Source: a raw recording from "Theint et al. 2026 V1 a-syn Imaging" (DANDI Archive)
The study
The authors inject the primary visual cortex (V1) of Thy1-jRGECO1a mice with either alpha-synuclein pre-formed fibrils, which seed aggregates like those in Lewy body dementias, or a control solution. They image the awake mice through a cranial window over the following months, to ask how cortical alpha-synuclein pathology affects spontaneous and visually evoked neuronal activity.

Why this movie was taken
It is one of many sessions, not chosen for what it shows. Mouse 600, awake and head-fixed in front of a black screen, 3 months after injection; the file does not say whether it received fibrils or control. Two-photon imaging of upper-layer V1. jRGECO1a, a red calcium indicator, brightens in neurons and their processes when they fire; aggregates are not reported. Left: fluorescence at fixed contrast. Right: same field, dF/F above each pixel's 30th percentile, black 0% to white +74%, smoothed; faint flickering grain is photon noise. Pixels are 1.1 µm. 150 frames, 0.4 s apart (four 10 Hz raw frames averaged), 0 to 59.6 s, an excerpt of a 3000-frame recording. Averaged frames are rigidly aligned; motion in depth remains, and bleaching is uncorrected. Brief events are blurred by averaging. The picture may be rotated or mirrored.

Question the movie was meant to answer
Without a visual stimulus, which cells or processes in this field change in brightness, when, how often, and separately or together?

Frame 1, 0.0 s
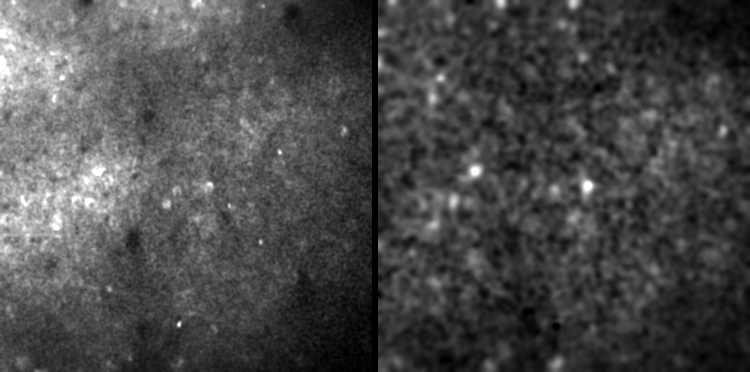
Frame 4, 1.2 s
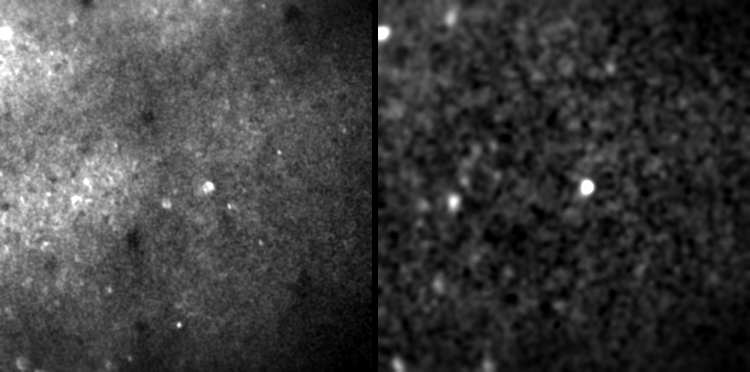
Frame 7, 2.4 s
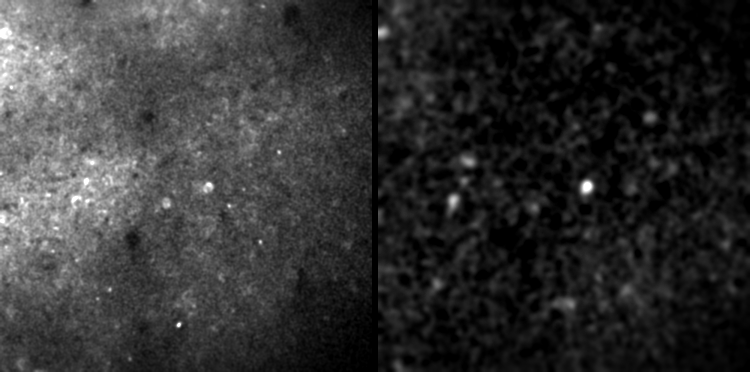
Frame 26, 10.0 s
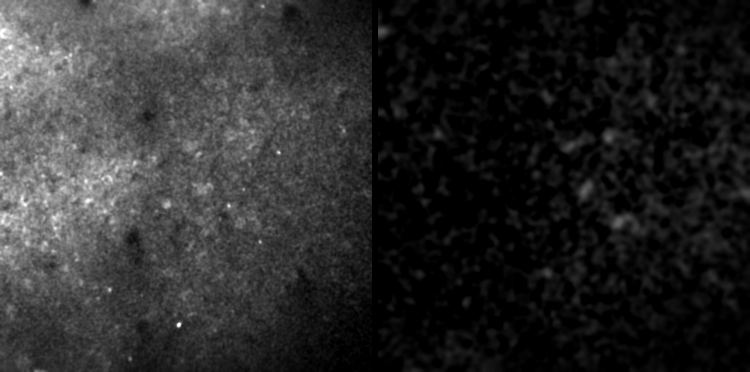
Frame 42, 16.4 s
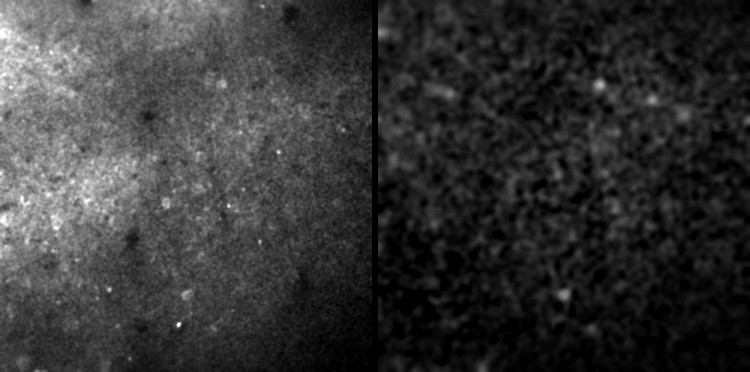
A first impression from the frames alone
The same set of neurons marks both high-activity epochs, early and after 40 s. Seen: cells active in the opening epoch return about 40 s later at matching positions. The central neuron is strong at 0 to 3.2 s and at 41.2 to 46 s. The left-hand neuron is raised at 0 to 3.2 s and at 44.0 to 47.6 s. The near-top neuron is raised at 0.0, 4.8 and 6.8 s and strongly at 40.0 to 40.8 s. One upper-left-edge cell is up at 1.2 to 2.4 s and at 40.8 s. The notes recognise only the central neuron's return. Inference: beyond a general rise, a particular subset may follow a shared state such as arousal or locomotion, distinct from the right-hand ensemble, which appears mostly between these epochs. Two epochs cannot establish this.

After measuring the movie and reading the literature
Some brain cells return together in bright spells
In an awake mouse facing a black screen, about nine of sixteen visual cortex neurons seen firing in one bright spell fired again 40 seconds later but hardly in between, and the group still tended to fire together in a recording of the same spot a month later.

First, what could not be tested. No running, pupil or video data were available, so the cause is unknown. The claim needs those, and more than two epochs; only 600 of 3000 raw frames were seen. The source paper was not available.

Seen: the field is 6-7% brighter than its median in frames 1-9 and 101-116. Of 16 cells active in the first spell, 9 are active in the second, against 0 or 1 in five other windows. Those cells came from a search over the whole clip, which helps the claim. Choosing cells on the first spell alone lowers it to 6 of 17, still above 0-2 of 17 elsewhere. Members burst together in the second spell beyond a ±1.2 s jitter.

The strict wording fails. Eighteen of 27 regions active in the second spell were not in the first set. The near-top neuron is strong only in the second spell, and the upper-left 'cell' is two cells. Groups also return between ordinary windows (6 of 18, 4 of 13), so a return does not need a bright spell. The opposition with right-hand cells came from choosing them for it; an unbiased choice does not support it.

The strongest test came from another session. The 4-month recording of this mouse shows the same field, displaced by 118 px. Thirteen of the 16 cells lie in the overlap. Their mean pair correlation there is 0.093, against -0.004±0.014 for random sets, and the matrix of 60 cells agrees across months (rho 0.204, null ±0.024). It collapses when the movies are misplaced by 10 px and survives removing distance, brightness, focus and, more weakly, the central neuron. Five of the 13 are not clearly active then, and the group is not recruited as a block: 5 of 13 against 11 of 47 others. So the shared tendency is stable but loose.

Depth motion is the main artefact. Sideways shift is at most 0.4 px and static puncta and vessel shadows hold, but inactive pixels share some change (r 0.39), so a small share remains possible. Averaging blurs timing below 0.4 s and the excerpt begins inside the first spell; neither creates the month-long match.

Inference: a recurring, lasting co-active group (0.85), perhaps driven by arousal or movement (about 0.5). Weak coupling to brightness speaks against a simple state signal. Recurrent V1 ensembles lasting weeks are already described (PMC8376248), and locomotion- or fidget-driven subsets too (PMC5030095; PMC9512619). What is left is one instance in one mouse of unknown treatment.

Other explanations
1. Intrinsic ensemble without behavioural trigger, about 0.35. For: kept over a month, bursts together, weak coupling to brightness. Against: both returns at 3 months fall in the two brightest spells. Cannot be separated from a state cause here.
2. Motion in depth showing the same out-of-plane cells twice, about 0.07; it could also imitate the month-long match. For: inactive pixels share change (r 0.39), template correlation dips in both epochs and slightly at 4 months (0.794 against 0.806). Against: static puncta and vessel shadows unchanged; agreement survives regressing out template correlation and brightness.
3. Chance or selection, about 0.05 for the two-epoch return. Selection inflated 9 of 16; the stricter 6 of 17 still exceeds 0-2 of 17.
4. Processing of the clip, about 0.03. Averaging four frames merges events within 0.4 s, so finer synchrony is unknown. The per-pixel baseline and the whole-clip search favour cells silent in the middle; rebuilding dF/F on the clip mean and picking on frames 1-9 kept the return. The excerpt starts inside epoch 1, so its onset is unseen. Rigid alignment leaves depth motion. None of these explains the 4-month match.

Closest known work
Nearest, opened in passages: PMC8376248. Two-photon imaging of mouse V1 layer 2/3, spontaneous ensembles; 54±3% of day-1 ensembles were preserved on later days and about half of the ensembles at days 43-46 were stable; some cells correlate positively and some negatively with locomotion. Same: co-active groups recurring within minutes and over weeks. Differs: there many mice, GCaMP6, 5 min sessions, running measured; here one mouse, 1 min clips, jRGECO1a, unknown treatment.
PMC5030095 (opened passages): in darkness 28±4% of V1 excitatory neurons respond to locomotion, 10±1% are inhibited. Differs: running measured.
PMC9512619 (opened passages): fidgets recruit trial-stable active, phasic and depressed neurons. Differs: event-aligned with video.
PMC8643497 (opened passages): fibril-seeded mice, somatosensory cortex, raised correlation during whisking. Differs: area, seeding site.
PMC11015011: abstract only. PMC6525101 and PMC4183303 could not be opened.
Left as new: only the instance, in a Thy1-jRGECO1a mouse of the fibril study; no new principle.

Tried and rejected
- Near-top neuron as an epoch-1 marker: rejected.
- 'The same set marks both epochs' in the strict sense: rejected; 18 of 27 epoch-2 regions are outside the epoch-1 set.
- Opposed right-hand group: my first test (r -0.35) chose cells for being active between epochs; the unbiased one does not support it.
- Set follows global brightness: rejected outside the epochs.
- Brighter windows resemble each other more as a rule: not supported, -0.02 here and -0.12 to 0.28 elsewhere.
- My earlier view that the 4-month field differs (by eye) was wrong; registration shows an overlap.
- Misplacing the 4-month movie: 10-14 px abolishes the agreement, as it should; at 6 px part remains (0.124), as expected for somata; the 20 px matrix value failed (NaN).
- Cannot be run: regression on running or pupil, and the other 2400 raw frames of the session.

